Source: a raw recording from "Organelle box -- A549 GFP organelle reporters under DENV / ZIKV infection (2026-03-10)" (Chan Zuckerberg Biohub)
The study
Live human lung adenocarcinoma cells (A549), each well carrying one GFP-tagged organelle marker, were imaged in 3D on a spinning-disk confocal in two uninfected wells, a Dengue-infected well and a Zika-infected well. The collection allows organelles and cell shape to be compared across these conditions.

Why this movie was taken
It is one of 32 uninfected control fields for the NPM1 marker (wells A1 and B1) and was not chosen for what it shows. Left panel: GFP-tagged NPM1, a nucleolus marker, as a maximum projection that may not span the cells' whole depth; gamma 0.7, fixed contrast, brightest parts can saturate. Right panel: label-free phase of the same field, one plane, reconstructed from brightfield. 0.353 µm per pixel. Only 4 frames, at 0, 6, 12 and 18 h after the first frame, so cells can move, divide or detach unseen in between. Filming began a few hours after virus was added to the infected wells; no virus dose is given. No channel reports infection. Bleaching, drift and focus were not corrected. Fields of one well may overlap and are not independent replicates.

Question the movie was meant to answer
Without virus, what do the NPM1-GFP signal and the cells look like over 18 h, as a baseline for the infected wells?

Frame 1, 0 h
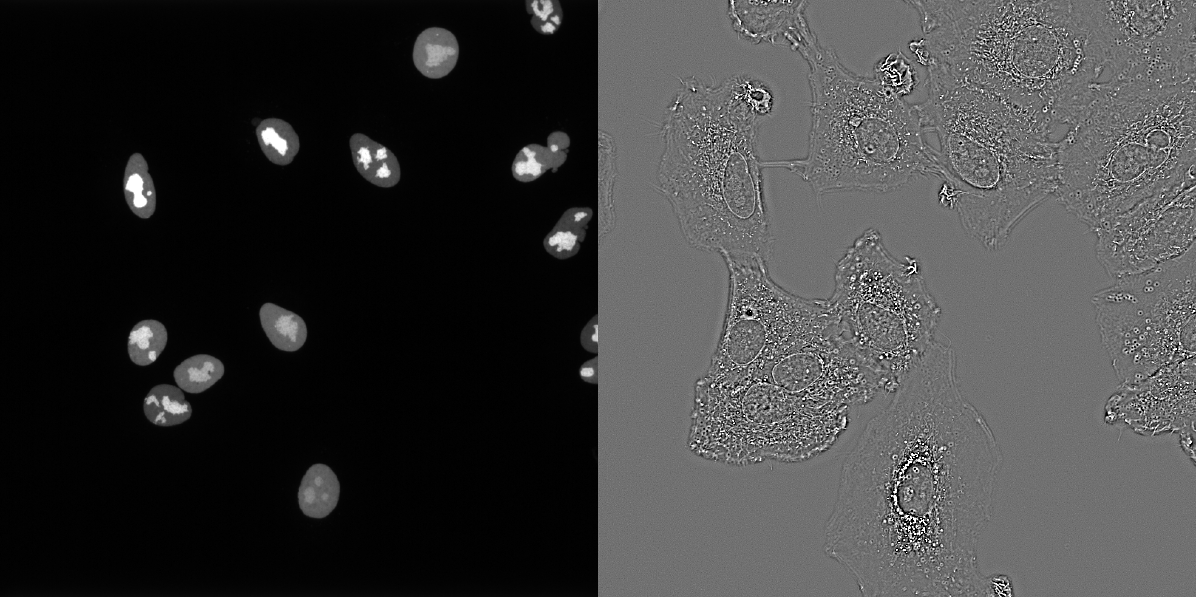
These A549 cells are building ribosomes in their nucleoli, and NPM1-GFP marks the outer granular layer where pre-ribosomal particles mature. From other work, NPM1 pentamers condense there with ribosomal RNA and ribosomal proteins (PMC4786410, PMC5827731), while exchanging with a nucleoplasmic pool. Nucleolar shape and the balance between the two pools therefore respond to rRNA synthesis and stress: inhibiting ribosome synthesis can make nucleoli compact and round (PMC9385865), and actinomycin or oxidative stress releases NPM1 (PMC5133708). This well provides the virus-free baseline for judging such changes after Dengue or Zika infection.

The cells in view are in interphase: NPM1 is confined to intact nuclei, with no condensed mitotic figures. Most nuclei hold one to a few large, lobed nucleoli over a dimmer nucleoplasm, a form consistent with active ribosome production, though activity is not measured here. Cells already differ without virus. Most concentrate NPM1 about three- to fivefold in nucleoli, but four of eleven whole nuclei do so only up to twofold. Their nucleoplasm is as bright as or brighter than in most other cells, so they seem to partition NPM1 differently rather than simply express less. The large, spread cell at the bottom is the extreme, with three small, round nucleoli and granules crowded around its nucleus; lower rRNA output is one possible cause. One nucleus on the right carries a rounded bud with a compact NPM1 body about 2.5 µm wide at its neck, probably a nuclear bleb or attached micronucleus. A much dimmer body about 3 µm across beside the upper strongly enriched nucleus may be a micronucleus that imports NPM1 poorly. The cells are flat and adherent, with open space to spread into, and a thin strand joins two neighbours, either a retraction tether or a leftover division bridge.

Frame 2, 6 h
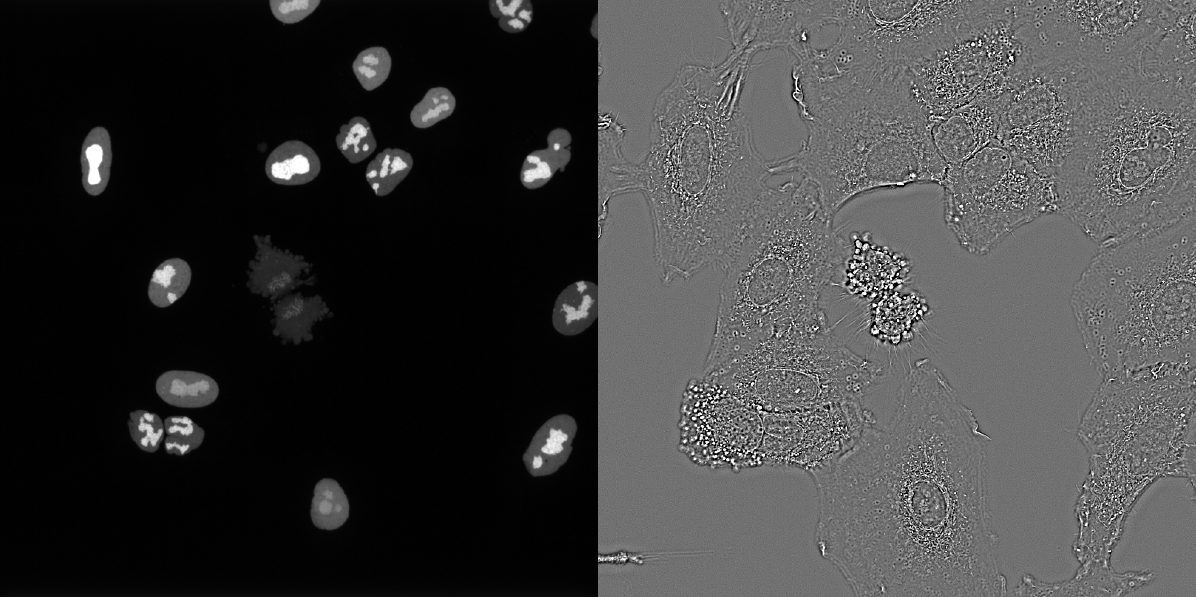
The A549 cells are cycling, and one is caught dividing. Two blebbing halves, anchored by retraction fibres, now lie near the spread cell, where an interphase nucleus with a weakly enriched nucleolus probably entered mitosis. NPM1 fills the cytoplasm of both halves and faintly outlines two facing chromosome masses about 11 µm apart, so the nuclear barrier is open and the nucleoli are dismantled: late anaphase or early telophase, with the cell body already pinched between them. From other work, mitotic CDK1 activity stops rRNA synthesis (PMC4449194) and phosphorylates NPM1, some of which coats chromosomes in a layer organised by Ki-67 (PMC4032110). Spreading through the whole cell probably explains much of the dimness. The blebs probably reflect cortical contraction during cytokinesis; the paired masses argue against apoptosis.

Three close pairs of nuclei, each matching a single earlier nucleus in place and in how strongly NPM1 is enriched, suggest divisions completed unseen. Two pairs have several ribbon-like nucleoli, consistent with recent reassembly at separate rDNA sites before fusion. One cell of the lower-left pair is crowded with bright round bodies, blebs or vesicles, at its free edge although its nucleus is already rebuilt, so such an edge alone does not mark mitosis. The spread cell keeps weak, round nucleoli, and the nuclear bud persists with its NPM1 body. Virus-free baseline therefore includes transient NPM1 dispersal and nucleolar remodelling.

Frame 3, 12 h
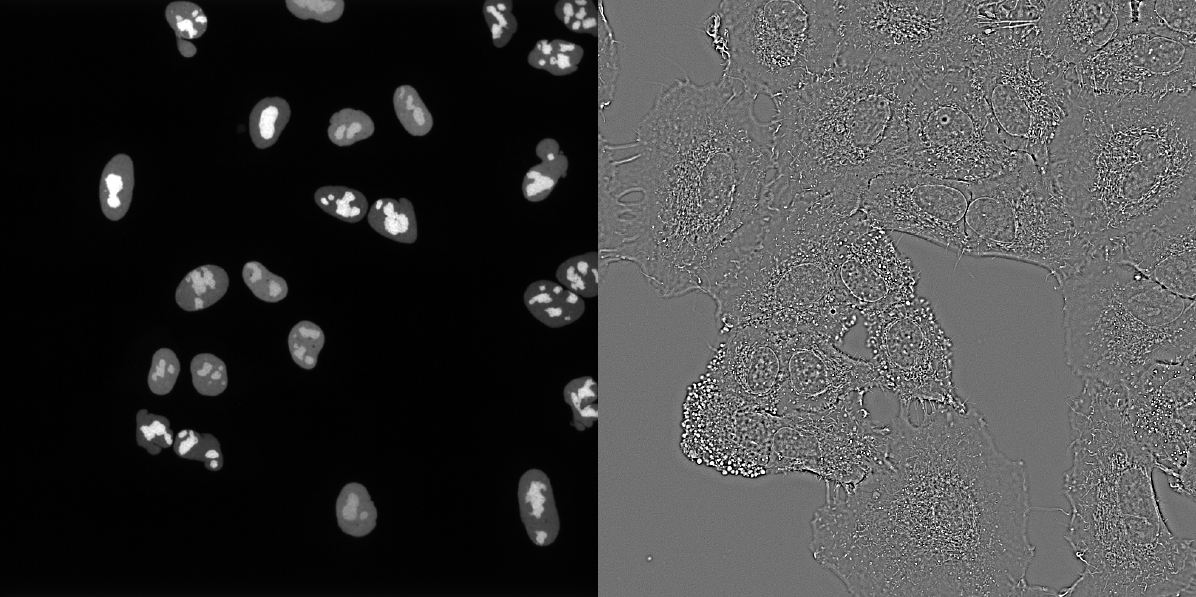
The cell caught dividing at 6 h has completed mitosis and rebuilt its nuclei. Two nuclei with the same weak nucleolar enrichment as the earlier cell now sit where its halves were, the cytoplasmic NPM1 haze is gone, and the daughters have flattened and spread, which further argues against apoptosis; round blebs or vesicles still bead their free edges. From other work, rRNA synthesis resumes as CDK1 phosphorylation is reversed (PMC4449194), and NPM1 is imported and reassembles. One daughter has two main nucleoli and the other several, so assembly at separate rDNA sites probably differs between sisters.

Nucleoli are also coalescing in cells that have not just divided. The spread cell, still with one nucleus, has exchanged three round nucleoli for one elongated mass and one small body, the clearest sign of fusion here. The older upper pair has moved about 17 µm down toward the open edge, and much of its ribbon-like NPM1 now forms one large mass plus smaller bodies, consistent with nucleoli fusing as G1 proceeds; in other human cells, nucleoli fuse throughout the cell cycle and take hours to round up (PMC6879204).

Above the lower-left pair, a single weakly enriched nucleus has been replaced by two similar ones; on the right, one has become an adjacent pair, so both probably divided unseen. The nuclear bud persists, while cells have closed one upper gap by spreading, migrating or both. No field-wide loss of NPM1 from nucleoli is visible.

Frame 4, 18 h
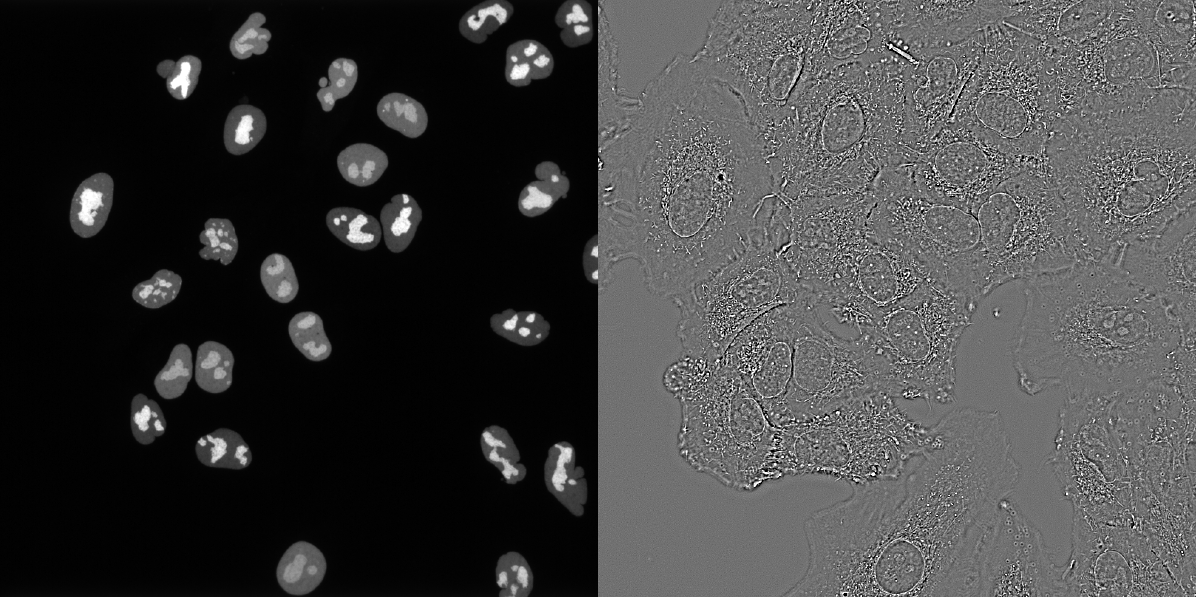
The cells keep cycling and rebuilding nucleoli without virus. On the left, one nucleus has been replaced by two with similar signal, so its cell probably divided unseen. Both carry a few larger NPM1 bodies and many small specks, and one is deeply indented, consistent with early G1, when separate nucleoli have yet to coalesce and the nuclear envelope is still smoothing. At the lower right, one long nucleus has given way to two smaller ones with similar enrichment, probably another division, though neighbours near the edge make the link less certain.

The older daughters look further along. One sister from the 6 h division now has two main NPM1 masses instead of several, resembling the other; in the pair above the lower-left cells, one nucleus has joined its bodies into a branched mass. Both changes fit liquid-like nucleolar fusion, and all four of these nuclei have grown, by about 15 to 30% in area. The brighter upper pair still keeps small bodies beside its main masses, so fusion remains incomplete.

The cells now cover about four-fifths of the field, slightly more than at 12 h, while the weakly enriched spread cell has moved about 28 µm farther down with its merged nucleolus intact. The nuclear bud on the right still holds its NPM1 body. Another lobed nucleus, near the upper edge, has a small NPM1-positive body beside it, probably a bleb or micronucleus. NPM1 remains concentrated in nucleoli, with no field-wide dispersal.

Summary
Without virus, these A549 cells grow, divide and rebuild nucleoli, where ribosomes are made. NPM1-GFP marks the granular layer around maturing pre-ribosomal particles. At 0 h it is concentrated in lobed nucleoli inside intact interphase nuclei, strongly in most cells and weakly in a few. By 6 h three close nuclear pairs suggest unseen divisions, and one cell is caught in late anaphase or early telophase: NPM1 fills its blebbing halves and faintly outlines two chromosome masses. From other work, CDK1 activity silences rRNA synthesis in mitosis, and its reversal lets synthesis resume (PMC4449194) as NPM1 returns. By 12 h that cell's daughters have flat interphase nuclei with nucleoli, some older daughters have larger, fewer NPM1 masses, and the undivided spread cell has merged three nucleoli into two. By 18 h fusion has probably gone further, while a new pair on the left carries many small bodies, consistent with early G1. Nuclei in view rise from about 14 to about 27, through division and probably entry from the edges, and the cells go from covering about 55% of the field to about 80%.

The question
Partly. All four frames show the baseline: NPM1 stays concentrated in nucleoli, with a median enrichment over nucleoplasm of about 3.3 to 4.2 and no trend, and no field-wide release, rounding or cell loss. The 6 h frame shows that dispersal also occurs in normal mitosis, and the 6, 12 and 18 h frames show fragmented nucleoli in probable new daughters, so neither feature alone would indicate infection. Weak enrichment alone would not either: at least a quarter of the measured nuclei here are below about twofold, and two other uninfected fields contain such nuclei too. One Dengue and one Zika field have overlapping medians. Six-hour gaps leave most divisions and fusions inferred, while saturation, projection and uncorrected bleaching or focus limit intensity comparisons. So few fields cannot set the normal range or show or exclude a viral effect.

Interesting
1. A nucleus on the right keeps an NPM1-positive bud for 18 h, with a compact NPM1 body of 4 to 5 µm² at its neck, nearly as bright as the main nucleolus. A separate rDNA cluster may sit at the bud's base, or a nucleolar fragment may be trapped there, unable to rejoin the main mass. Its persistence is clear, its cause uncertain. Lamin and DNA labels, an rDNA probe and photobleaching of the bud could distinguish a bleb from a micronucleus and show whether the body is active.

2. The partition of NPM1, rather than its amount, seems to be inherited. Weakly enriched nuclei have brighter nucleoplasm than strongly enriched ones, and only modestly lower total signal. In the division caught at 6 h and in several inferred ones, daughters match the mother: about twofold gives twofold, and fourfold gives four- to fivefold. This could reflect stable differences in rRNA output, in nucleolar binding partners or in the tagged protein itself. Confidence is moderate, since most links are inferred. Frequent tracking with total NPM1 staining, nascent-rRNA labelling and genotyping of sorted clones would test it.

3. Nucleolar fusion seems slow and uneven: the upper pair keeps small bodies beside large, irregular masses 12 h after first appearing, while the spread cell's nucleoli merged between 6 and 12 h. From simulations, the chromatin network can hinder coalescence (PMC8613291); rRNA synthesis may oppose rounding as well. Confidence is low to moderate. Minute-scale 3D imaging, with and without RNA polymerase I inhibition, would test this.

